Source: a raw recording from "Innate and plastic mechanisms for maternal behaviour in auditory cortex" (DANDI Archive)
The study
Mouse pups away from the nest emit ultrasonic distress calls, and virgin females can learn to retrieve them while co-housed with a mother and litter. The authors imaged calcium in excitatory or inhibitory neurons of female auditory cortex during pure tones, recorded pup calls and calls morphed to be faster or slower, asking how much call sensitivity is innate and how experience and oxytocin shape it.

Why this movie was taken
It is one of many recordings made to compare responses across sounds, cell types and pup experience; it was not chosen for what it shows. It films left auditory cortex in vivo in a pup-experienced (co-housed) virgin C57BL/6 female. The single grey panel shows a calcium indicator (name not recorded) in excitatory neurons; a cell brightens as calcium rises with firing. Tempo-morphed pup calls (changed interval between syllables) were played, but sound times are not stored, so changes cannot be tied to a call. The clip is 232 frames, about 0.26 s apart, 0 to 59.14 s, from raw frames 51-284 of 820. A centred 3-frame running mean (0.8 s) and slight smoothing blur fast events. Contrast is fixed, gamma 0.7; there is no motion or bleaching correction. Scale is not recorded; the picture may be rotated or mirrored.

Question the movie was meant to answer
Do excitatory neurons in this field change brightness while morphed pup calls are played, and if so which ones, when and for how long?

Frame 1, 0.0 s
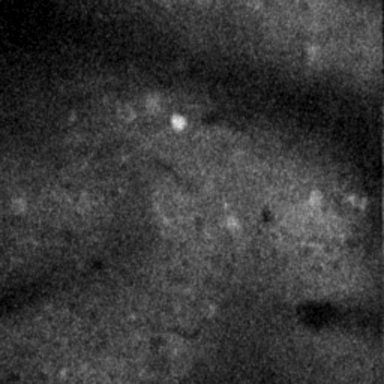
This is a patch of living auditory cortex in a virgin female who has learned about pups by living with a mother and litter. Its excitatory neurons, presumably mostly pyramidal cells, receive sound-driven input from thalamus and neighbouring cortex. When one fires, voltage-gated channels admit calcium, the indicator brightens, and the signal decays over roughly a second or more as calcium is pumped out, so brief bursts outlast the spikes. In awake rats, a given sound strongly drives fewer than 5% of auditory cortical neurons at any instant (PMC2214813), and many neurons answer particular vocalisations reliably but respond better at natural speed than when the calls are compressed or stretched (PMC4073926). The experiment probs tempo tolerance of this kind by changing the interval between syllables.

At the start the population looks mostly quiet. A diffuse haze of labelled dendrites and axons, the neuropil, fills the tissue, and only a few somata and a small cluster of profiles at the large vessel's edge stand out. The broad dark band and smaller dark patches are probably blood vessels, which absorb light and shadow the tissue beneath. One compact soma beside the large band is far brighter than the rest. It may be firing now, or it may hold high resting calcium or excess indicator, as overfilled or unhealthy cells do; one frame cannot separate these. If its brightness falls and recovers, activity becomes the better reading.

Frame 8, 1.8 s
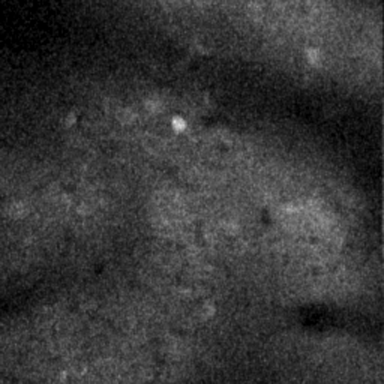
The tissue moves slightly in depth here, so for about a second a different slice of the same cortex is in focus and changes in faint cells cannot be read as firing. The fine texture departs from its usual pattern between about 0.8 and 1.8 s, and dark lines that are probably capillaries blur or vanish. Calcium cannot remove a capillary from view, but a breath, heartbeat or body movement that shifts the brain by a few micrometres can.

The small cluster of profiles near the large vessel's edge is probably a real exception: two neighbouring bodies dim together and smoothly from 0.3 s, before the shift, and stay dark at 1.8 s as the texture returns. That fits calcium clearing after firing that began before the clip better than lost focus alone.

The soma across the large vessel brightens by 1.0 to 1.3 s, then softens by 1.8 s. A short burst could do this, but it coincides exactly with the shift, so focus remains an equal explanation. The brightest soma stays bright throughout, dimming only slightly. That fits sustained calcium or high indicator content better than a single brief burst, though 1.8 s is too short to decide.

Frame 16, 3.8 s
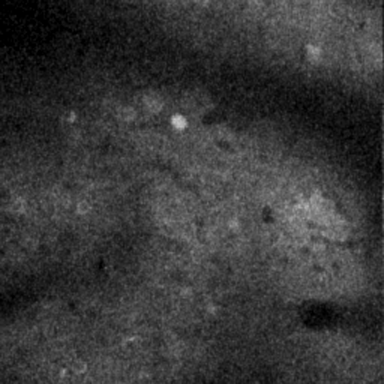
The cortex has settled back into its usual plane, and the soma across the large vessel probably gives a small calcium transient. After a low at 1.8 s it peaks near 2.3 to 2.6 s, falls to about half by 3.3 s and is rising again at 3.8 s, while the surrounding texture stays steady. Small repeated bursts fit this better than one burst followed by a single decay. Fine dark lines, probably capillaries, are again distinct beside the brighter neuropil patch and near the centre by about 3.1 to 3.8 s.

A small spot near the central capillary rises at 2.3 s, peaks at 2.6 s and is gone by 3.3 s. With the plane steady it is probably a brief calcium event in a neurite, although a process only grazing the focal plane would need very little movement to appear.

A few faint cells now look ring-shaped, as expected when the indicator fills cytoplasm but is excluded from the nucleus. The brightest soma remains steadily bright and looks filled, which fits indicator in the nucleus of an overfilled cell, a sign linked to damage (PMC5904127), though a slice missing the nucleus could look the same.

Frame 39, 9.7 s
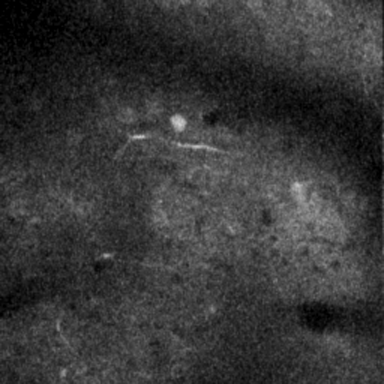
Individual excitatory neurons now give clear calcium transients, scattered and staggered rather than shared across the population. The largest is in a bright body cut by the field's edge across the large vessel: it rises from 5.1 s, peaks at 5.9 to 6.1 s and decays over about three seconds. The soma across the vessel is brightest at 4.6 to 5.6 s and fades almost completely by 9 s, as calcium clears. The brightest soma also rises by about a quarter at 6.7 to 7.2 s and falls back, its first sign of activity.

Short segments light up near the central capillary at 5.6 to 6.1 s, fade, and are followed by another at 7.7 s. A cell at the edge of the bright neuropil patch brightens from 8.2 s, peaks near 9.0 s with fine processes beneath it, and softens by 9.7 s; the cluster at the vessel's edge brightens with it.

By 9.7 s a long, thin process, dark a second earlier, shines beneath the brightest soma, with an aligned segment that rises in step and probably belongs to the same cell. A spot beside the lower-left vessel is also lighting. These are probably dendrites or axons filled with calcium by spikes or local dendritic events; the tissue's static texture and vessels hold still, so refocusing is unlikely. No response can be tied to a call.

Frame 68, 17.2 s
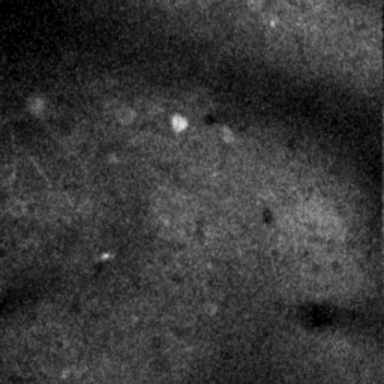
The brightest soma now gives its most convincing transient so far. It drifts slowly down from 11.0 to 14.6 s, then rises by about 80% between 14.8 and 15.9 s, with a short process, probably a dendrite, visible at its base, and has partly faded by 17.2 s. Nearby vessels and the static texture keep their places, so a burst of spikes followed by calcium clearance explains this better than refocusing. The cell can be active, although its high baseline may still reflect excess indicator.

Activity also moves among neurites. The long process is dark by 11.0 s. A short neurite near the centre and a segment below it light together at about 11.5 s, and a short process right beside the brightest soma flares at 12.5 to 13.3 s and is gone by 14.6 s, before the soma itself fires. The spot near the lower-left vessel peaks at 10.2, 12.8 and 16.4 s in a steady plane, so it is probably activated repeatedly; its last rise follows the soma's by under a second. By 17.2 s a soma along the large vessel's edge and another on the far left have brightened. Firing remains sparse and staggered, with no population-wide response.

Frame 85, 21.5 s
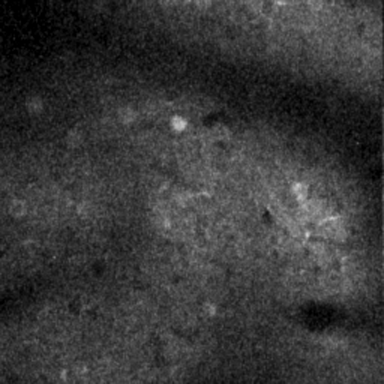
Activity has shifted to the bright neuropil patch, where a cell at its edge is probably firing repeatedly. It starts to rise at 17.9 s, is clear by 18.4 to 19.5 s and holds a plateau to 21.5 s. Staying bright for about three seconds suggests renewed spikes or slow calcium clearance. This is probably the cell that brightened at 8.7 s, making it a candidate for recurrent responses. At 21.0 to 21.5 s several thin neurites within the patch light up abruptly, and a short neurite nearer the centre begins to. Those in the patch could be dendrites or axons of this cell or its neighbours, since no continuous link is visible.

Elsewhere calcium is falling: the brightest soma dims gradually, the far-left soma peaks near 17.9 s and fades over about three seconds, and the spot near the lower-left vessel is gone by 19.5 s. These fades run at different rates while the capillary beside the active patch and the static texture stay put, so calcium clearance explains them better than a drift in depth. One or two other short neurites flicker near 19 s.

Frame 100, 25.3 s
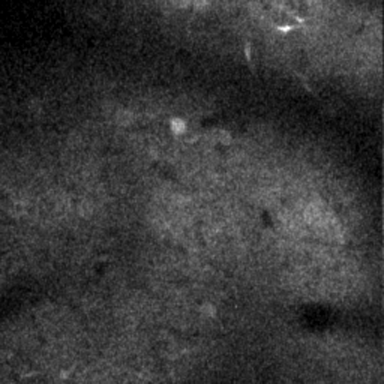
The local burst of activity in the bright neuropil patch ends as calcium rises in neurites elsewhere. The cell at the patch's edge and the thin processes beside it fade from 22.0 s and are largely gone by 24.1 s. The nearby capillary stays in focus, so calcium clearance after firing is the likeliest cause. Meanwhile the spot beside the lower-left vessel lights up again at 22.0 s with a thin process attached, peaks near 22.8 s and is gone by 25.3 s, a rise and decay that fit a further calcium transient in a recurrently active neurite.

Across the large vessel, a bright profile at the field's edge peaks near 23.6 s; one neurite segment brightens at 24.1 s and a neighbouring one by 24.6 s; at 25.3 s they shine strongly, with fainter processes nearby. They may be branches of one active dendrite or axon. However, the brightest soma dims and shifts slightly at 25.3 s as a ring-shaped cell appears beside it, so a small tissue movement probably contributes to these latest changes. The neurites' staggered timing still argues against a population-wide response.

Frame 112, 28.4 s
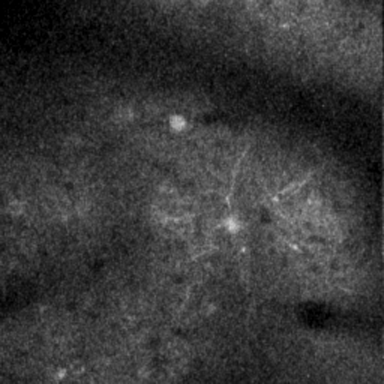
The clearest neuronal event so far is under way: a cell near the central capillary probably fires a burst, and calcium rises in its body and branches together. It is undetectable at 27.4 s, faint at 27.9 s and bright by 28.4 s. A long process runs from it toward the large vessel, as expected if spikes spread back into the dendrites. Neurites beyond the capillary and others below light up in the same second; they may belong to this cell or to co-active neighbours, as few visibly connect. The capillary and brightest soma hold their places, so refocusing alone is unlikely. The bright body could instead be an apical trunk seen end-on, with its tuft spreading around it, but the short processes leaving it make a soma more likely.

Just before this, other cells take their turn. The neurites across the large vessel fade between 25.9 and 26.9 s, supporting a decaying transient rather than movement alone, and another there lights by 27.6 s. Short segments left of centre brighten from 26.4 s and fade by 27.9 s. A compact cell near the field's bottom edge and a short neurite beside the round vessel both flare at 27.1 to 27.9 s and then fade. Sparse activity has given way to a locally coordinated event, but no call can be assigned to it.

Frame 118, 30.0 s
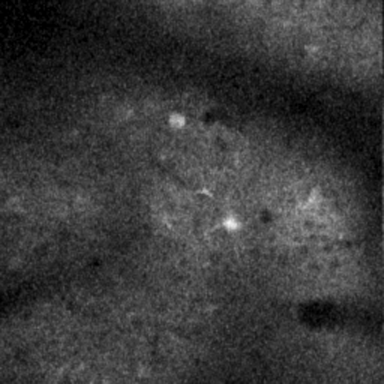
The neuron near the central capillary keeps its calcium high while most of the neurites that lit up with it go dark. Its body stays bright, and is slightly brighter by 30.0 s. Its long process fades from the far end inward between 28.7 and 29.7 s, and the neurites beyond the capillary are nearly gone by 29.4 s. Thin dendrites have a large membrane area for their volume, so they usually clear calcium faster than somata; continued spiking could also sustain the body.

However, a slow depth shift probably contributes: the capillary and small dark profiles near the brightest soma sharpen from about 29.2 s, and an oblique dendrite would leave focus in this same sequence. A short process on the body's other side becomes clearer, which the shift could also explain. The persisting body may be a soma, but an end-on trunk would survive refocusing too.

A separate short neurite, barely hinted at by 29.7 s, is bright at 30.0 s, and a cell-sized area in the bright neuropil patch brightens from 29.4 s; both are candidates for new activity.

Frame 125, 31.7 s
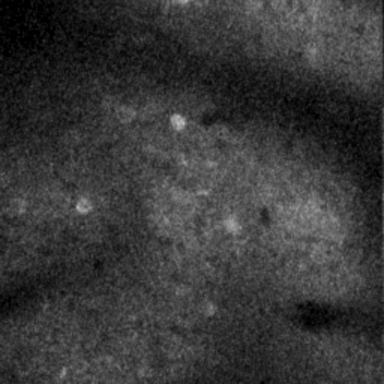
Calcium is falling in the neuron near the central capillary while other excitatory cells start to brighten. The central body dims steadily from 30.2 s, and by 31.7 s only a soft, broader glow remains; its short process is gone by about 30.7 s. This gradual loss fits calcium clearance once spiking slows, but the broadening suggests that the body is also leaving focus.

A cell distinct from the far-left soma of 17 s is only a faint patch at 30.0 s, stands out by 31.2 s and becomes a bright ring by 31.7 s, as expected for cytoplasmic indicator excluded from the nucleus. Its neighbour stays dim, which favours a real transient. However, the static texture departs most from its usual pattern at 30 to 31.2 s, so depth is shifting too and refocusing may sharpen the ring.

Across the large vessel, the soma gives a small rise at 30.2 to 30.7 s and dips by 31.2 s, and the body cut by the field's edge brightens from 30.2 s, peaking near 30.7 s. The short neurite lights along more of its length by 30.2 to 30.5 s and mostly fades by 31.2 s, a brief event. The cell-sized area in the bright neuropil patch also fades. Activity still passes between cells rather than recruiting the whole population.

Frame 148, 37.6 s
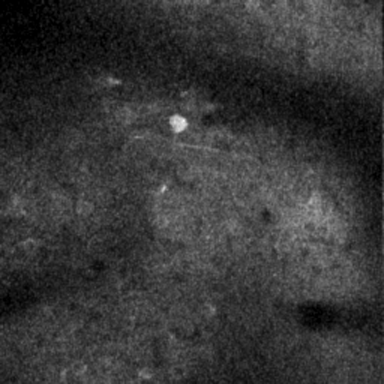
Two excitatory neurons probably fire in turn, each leaving a calcium transient. The soma across the large vessel is faint at 31.7 s, peaks near 32.5 s, then dims until almost gone at 37.6 s, with a shoulder at 34 to 35 s. A fast rise and roughly four-second decay in place fit a burst of spikes followed by calcium clearance, slowed by a few further spikes. This is its clearest transient.

As it fades, the brightest soma, steady until 36.6 s, brightens by about half to a peak at 37.4 s and is already dimming at 37.6 s. A long thin process beneath it, with its aligned segment, appears only as the soma begins to fall. It lies exactly where the process lit at 9.7 s, when the soma did not fire, so it probably belongs to another neuron. A cell near the large vessel's edge, with a short pointed process, also begins to brighten from 36.4 s.

The ring-shaped cell dims by 32.8 s but stays faintly visible, favouring a brief transient over lost focus. The central body fades through about 36 s. A neurite below the lower-left vessel lights at 34.6 s, and one left of centre peaks at 36.6 s, each only briefly.

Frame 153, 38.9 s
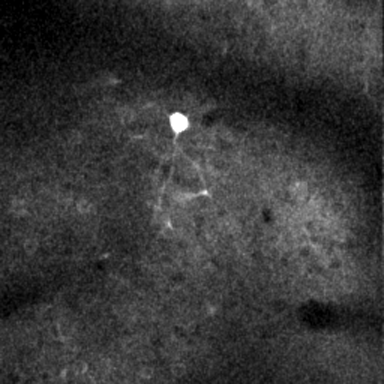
The brightest soma is now firing what is probably a strong burst, its largest transient so far, and calcium fills its dendrites too. It dims from 37.6 to 38.1 s, then climbs to saturate the display by 38.7 to 38.9 s. A stalk at its base becomes clear by 38.7 s and forks into two long branches by 38.9 s, as expected if spikes spread back into the dendrites. The branches and body rise within the same half second, and the frame averaging prevents reading a direction of spread. The tissue's static texture does not change as the tree appears, so refocusing is unlikely to have revealed it. A slightly dimmer centre at 38.4 to 38.7 s hints at partial nuclear exclusion, weakening the overfilling idea.

A bright node near the end of one branch, with a soft glow beside it, is visible by 38.7 s, and a short segment below it lights at the same moment. Both sit where a short neurite and its partner lit at 30.2 s without the soma, so they probably belong to a second neuron that is co-active now.

The long process beneath the soma peaks near 38.1 s and fades as the soma rises, so it probably belongs to yet another neuron. The cell near the large vessel peaks at about 37.9 s.

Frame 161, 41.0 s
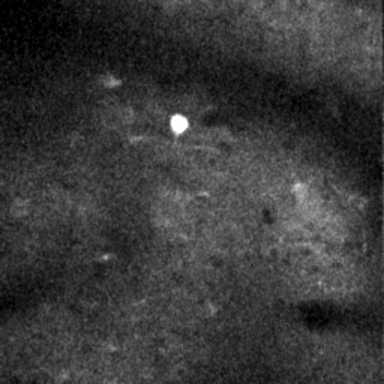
The brightest soma holds its calcium high while its dendritic tree goes dark, much as the central neuron did at 28.7 to 29.7 s. Both long branches persist at 39.4 s, are faint by 39.7 to 39.9 s and gone by 40.2 s, leaving only the stalk. The soma saturates the display, but the glow around it still holds about three quarters of its peak at 40.2 s, so the body is clearing calcium too, only more slowly. In living mouse cortex, calcium events decay more slowly in somata than in dendrites (PMC6974354), and the static texture around the tree does not shift, so compartment differences explain this better than depth. The node outlasts its branch, as expected if it belongs to another neuron.

Activity then moves on. The spot near the lower-left vessel flares by 39.7 s with a long thin process attached, then fades from 40.4 s; this supports a recurrently active neurite. The long process beneath the soma and its aligned segment light again at 40.2 to 40.7 s, crossing the soma's stalk without joining it visibly. By 40.7 to 41.0 s the cell near the large vessel's edge and the cell at the neuropil patch's edge brighten, probably firing again.

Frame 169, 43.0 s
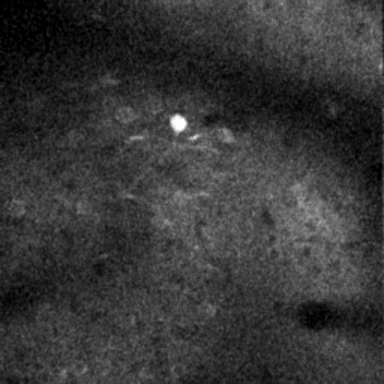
A group of neurons in and around the bright neuropil patch probably fires together. The cell at the patch's edge is at its peak at 41.0 to 41.7 s; the small cluster at the large vessel's edge, a thin process leading to it and several neurites across the patch light within the same half second; and a faint body inside the vessel's shadow follows. Most are fading by 42.5 s. They may share input or be branches of a few cells, since few visibly connect. This is the widest co-activation so far, yet it stays local.

A short process beside the brightest soma then carries a transient: faint at 41.7 s, bright by 42.0 to 42.2 s and softening by 43.0 s. A neighbouring soma emerges from 41.2 s with a thin process, peaks near 41.7 s and remains visible to 43.0 s, so it is probably firing too.

The long process beneath the brightest soma and the segment to its left go dark at 41.7 to 42.0 s and relight together by 42.8 to 43.0 s. Vessels and static texture do not move, so this is probably one neurite activated again rather than a shift in depth. The lower-left spot fades. The brightest soma still saturates but its outline and surrounding glow shrink, so its calcium is falling.

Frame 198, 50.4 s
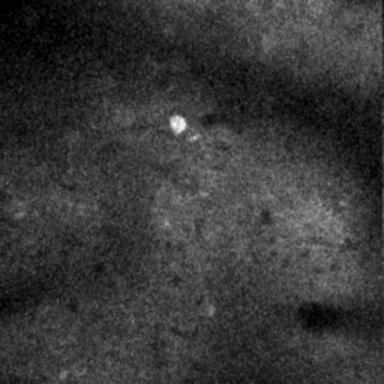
The brightest soma is clearing the calcium from its large burst. It drops out of display saturation by 44.3 s and dims slowly to 47.9-49.2 s, while neighbouring vessels stay recognisable. That decay confirms a real transient on top of a high baseline. By 50.4 s it is brighter again and the short process beside it relights, so they may be firing together, though the process could belong to another cell.

The long process beneath it and the segment to its left are dark by 44.3 s, light weakly together at about 48 s and are gone by 49.2 s. Repeated activation in step fits two visible parts of one recurrently active neurite.

Elsewhere, brief events remain scattered: a process at the field's edge at 43.5 s, a neurite near the central capillary at 44.0 to 44.3 s, the lower-left spot and a cell-sized area below the round vessel at 46.6 s, a neurite across the large vessel at 47.4 s, and a spot in the neuropil patch at 48.9 s. Each largely fades within about a second, with no population-wide response.

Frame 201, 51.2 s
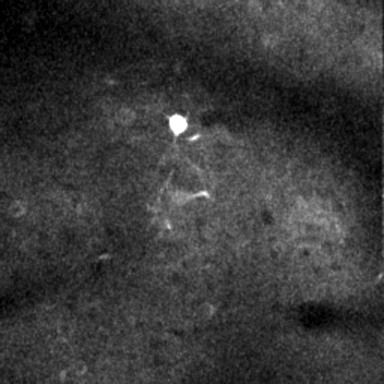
The brightest soma is probably firing a second strong burst, and calcium again fills its dendrites. It climbs from its partly cleared level at 50.4 s to saturate the display by 50.9 s. Its stalk and forked branches emerge by 50.9 s, along with two short stubs on its opposite side. The same tree lit during the 38.9 s burst, which supports it belonging to this cell and spikes spreading back into it. Vessels and static texture look the same before and during the burst, so the branches light from calcium rather than from refocusing.

Neighbours join in. The short process beside the soma brightens in step, though a gap still separates them, and it has fired without the soma before. The node at the end of one branch, clear by 50.7 s, is now a thick process tapering from a soft, cell-sized glow, so it probably belongs to a second, co-active neuron. The short segment below brightens with it, as at 38.9 s, and may be part of the same cell. By 51.2 s the spot near the lower-left vessel begins to light. Shared input could drive this local cluster; no call can be assigned.

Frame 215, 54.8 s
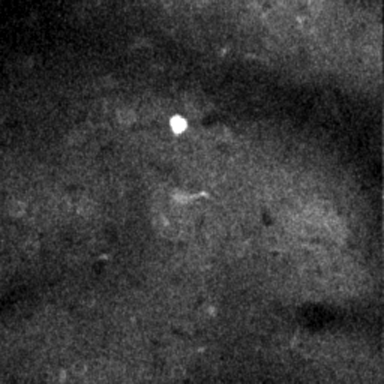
The brightest soma again holds its calcium high while its dendrites go dark: the forked branches fade from 51.5 s and are gone by 52.5 s, along with the short process beside the soma. The body stays saturated, but the glow around it still holds about 70% of its peak when the branches vanish, repeating the 39-41 s sequence and consistent with faster clearance in thin branches.

It then probably fires again, more weakly. At 53.0 to 53.8 s the saturated outline and the glow enlarge, the stalk sharpens and the forks return faintly, then all decline. The thick process with its cell-sized glow and the short segment below also dim by 52.5 s, flare at 53.2 s and soften. They rise together each time, so they are probably parts of one neuron sharing drive with the soma; the vessels and static texture do not shift.

The spot near the lower-left vessel flares by 51.7 s with its long thin process, peaks near 52.2 s and fades. It followed the soma's previous burst about as closely, hinting at shared or sequential drive, but it has also lit without a burst, so coincidence remains possible. From 53.0 s, different neurites light across the large vessel. Activity remains local and staggered.

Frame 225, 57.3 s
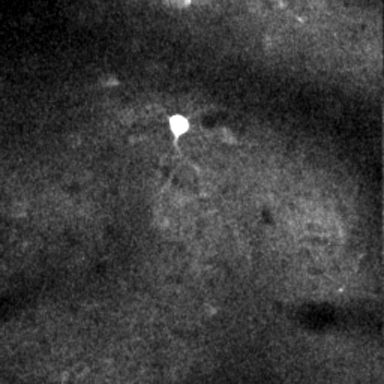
The brightest soma probably fires a third strong burst, adding calcium before it has cleared the last load. It stays saturated, so the rise shows in its enlarging outline and surrounding glow from 56.6 s and in its dendrites: a stub at its base from 56.1 s becomes the full stalk and forked branches by 57.3 s. This repeat of the tree strengthens the case that it belongs to this cell.

Just before, the long process beneath the soma and the segment to its left light up together by 55.6 s, peak near 56.1 s and are nearly gone by 57.3 s. This supports one recurrently active neurite. It also preceded the 38.9 s burst, but it lit at 9.7, 40.5, 43 and 48 s with no burst following promptly, and did not light just before the 50.9 s burst, so the evidence that it drives the soma is weak.

The cell near the large vessel gives a transient peaking around 56.1-56.6 s, while the thick process fades without joining this burst. The static texture stays close to its usual pattern, so refocusing is not the main cause. At 57.3 s the body cut by the field's edge across the large vessel, last strongly active near 6 s, lights abruptly again.

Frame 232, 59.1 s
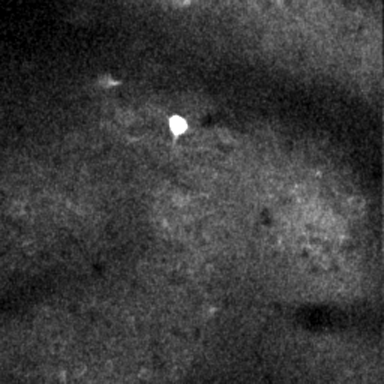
The brightest soma keeps its calcium high after the third burst, while its dendrites again go dark. Both forks are clearest at 57.6 to 57.9 s and gone by 58.6 s, leaving the stalk. The glow around the saturated body is still above three quarters of its peak then, so the branches have cleared faster than the body; the tissue's static texture gives no sign of a matching depth shift.

A small bright point brightens by 57.9 s and is gone by 58.9 s. It lies well along from the lower-left spot, near the line of the thin process that had lit with it, but the spot itself stays dark. The spot therefore followed the two earlier large bursts but not this one, which weakens the hint of sequential drive.

The cell near the large vessel brightens from 58.1 s with its short pointed process, probably a new transient, while the body at the field's edge fades. By 59.1 s small points light in the neuropil patch, and its edge cell and the cluster at the vessel's edge begin to rise, as they did together near 41.5 s, so a new local event is probably starting.

The clip thus ends with sparse, staggered firing dominated by one recurrent cell; whether calls drive it remains unknown.

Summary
Excitatory neurons of auditory cortex integrate thalamic and cortical input. Spiking admits calcium, which the indicator reports and which clears over seconds. The plane shifts in depth at about 1 to 1.8 s, near 25.5 s and at 29 to 33 s; otherwise the static texture is steady, so most brightening is probably activity. Short neurites and scattered cells brighten at different times, most for one to a few seconds, and many recur. A body at the field's edge fires at 6 s and again at 57.5 s. The brightest soma gives a modest transient at 15.9 s; a cell at the edge of the neuropil patch is active at 9, 18 to 22 and 41 s. At 28.4 s a central neuron and surrounding neurites light together. A ring-shaped cell follows at 31.7 s, then a soma across the large vessel at 32.5 s, which decays over about four seconds. Near 41.5 s the patch-edge cell, a small cluster and several neurites light together.

The brightest soma then dominates, with probable strong bursts near 38.9, 50.9 and 57.5 s and a weaker one near 53.4 s. Each lights the same stalk and forked branches, probably its dendrites; the branches darken within about a second while the body stays bright. Activity stays sparse and staggered, with no population-wide response.

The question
Partly. Some excitatory neurons change brightness, but nothing can be tied to morphed calls because sound times are missing. The brightest soma shows it best: moderate at 50.4 s, saturated from 50.9 s and still saturated at 59.1 s, with an earlier burst that saturates from 38.7 s and leaves saturation by 44.3 s. The central neuron (28 to about 36 s), the soma across the vessel (4 to 9 s and 32 to 37 s), the body at the field's edge (5 to 9 s, and from 57 s) and the neuropil-patch cell (8 to 11, 18 to 23 and 39 to 43 s) give probable transients. The ring-shaped cell (31.2 to 32.5 s) is less certain because it brightens as the plane shifts. Neurites mostly last a second or two. Saturation hides the largest peaks, although the glow around the soma shows when its calcium is falling.

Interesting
1. The brightest soma bursts more strongly late in the clip, and its last two large bursts are only about 6 s apart. In another recording of the same field it also bursts repeatedly and returns to a low level between bursts, which argues against a permanently overloaded cell. Changing drive or arousal could explain the timing. Stimulus times, unsaturated traces and simultaneous electrical recording would separate these.

2. Its branches darken before its body after all three large bursts: they are at or near background when the glow around the soma still holds about 70 to 80% of its peak. The static texture does not shift then, so slower somatic decay, known from in vivo imaging (PMC6974354), is the likeliest cause (confidence fairly high; saturation prevents a direct somatic decay time). Fast volumetric imaging with a calcium-independent structural label would test this.

3. A thick process and a short segment near the ends of the branches light together every time (11.5, 22, 30, 39, 51 and 53 s), so they are probably one neuron; it joins the soma's bursts at 39, 51 and 53 s but also fires alone and skips the burst at 57.5 s. A long process lights before the 38.9 and 57.5 s bursts but also at 9.7, 40.5, 43 and 48 s, and a distant spot follows the first two large bursts but not the third. Shared drive is possible for the first pair; for the others confidence is low. Cross-correlation against shuffled timing across the full recording, then targeted optogenetic stimulation of the soma, would test it.

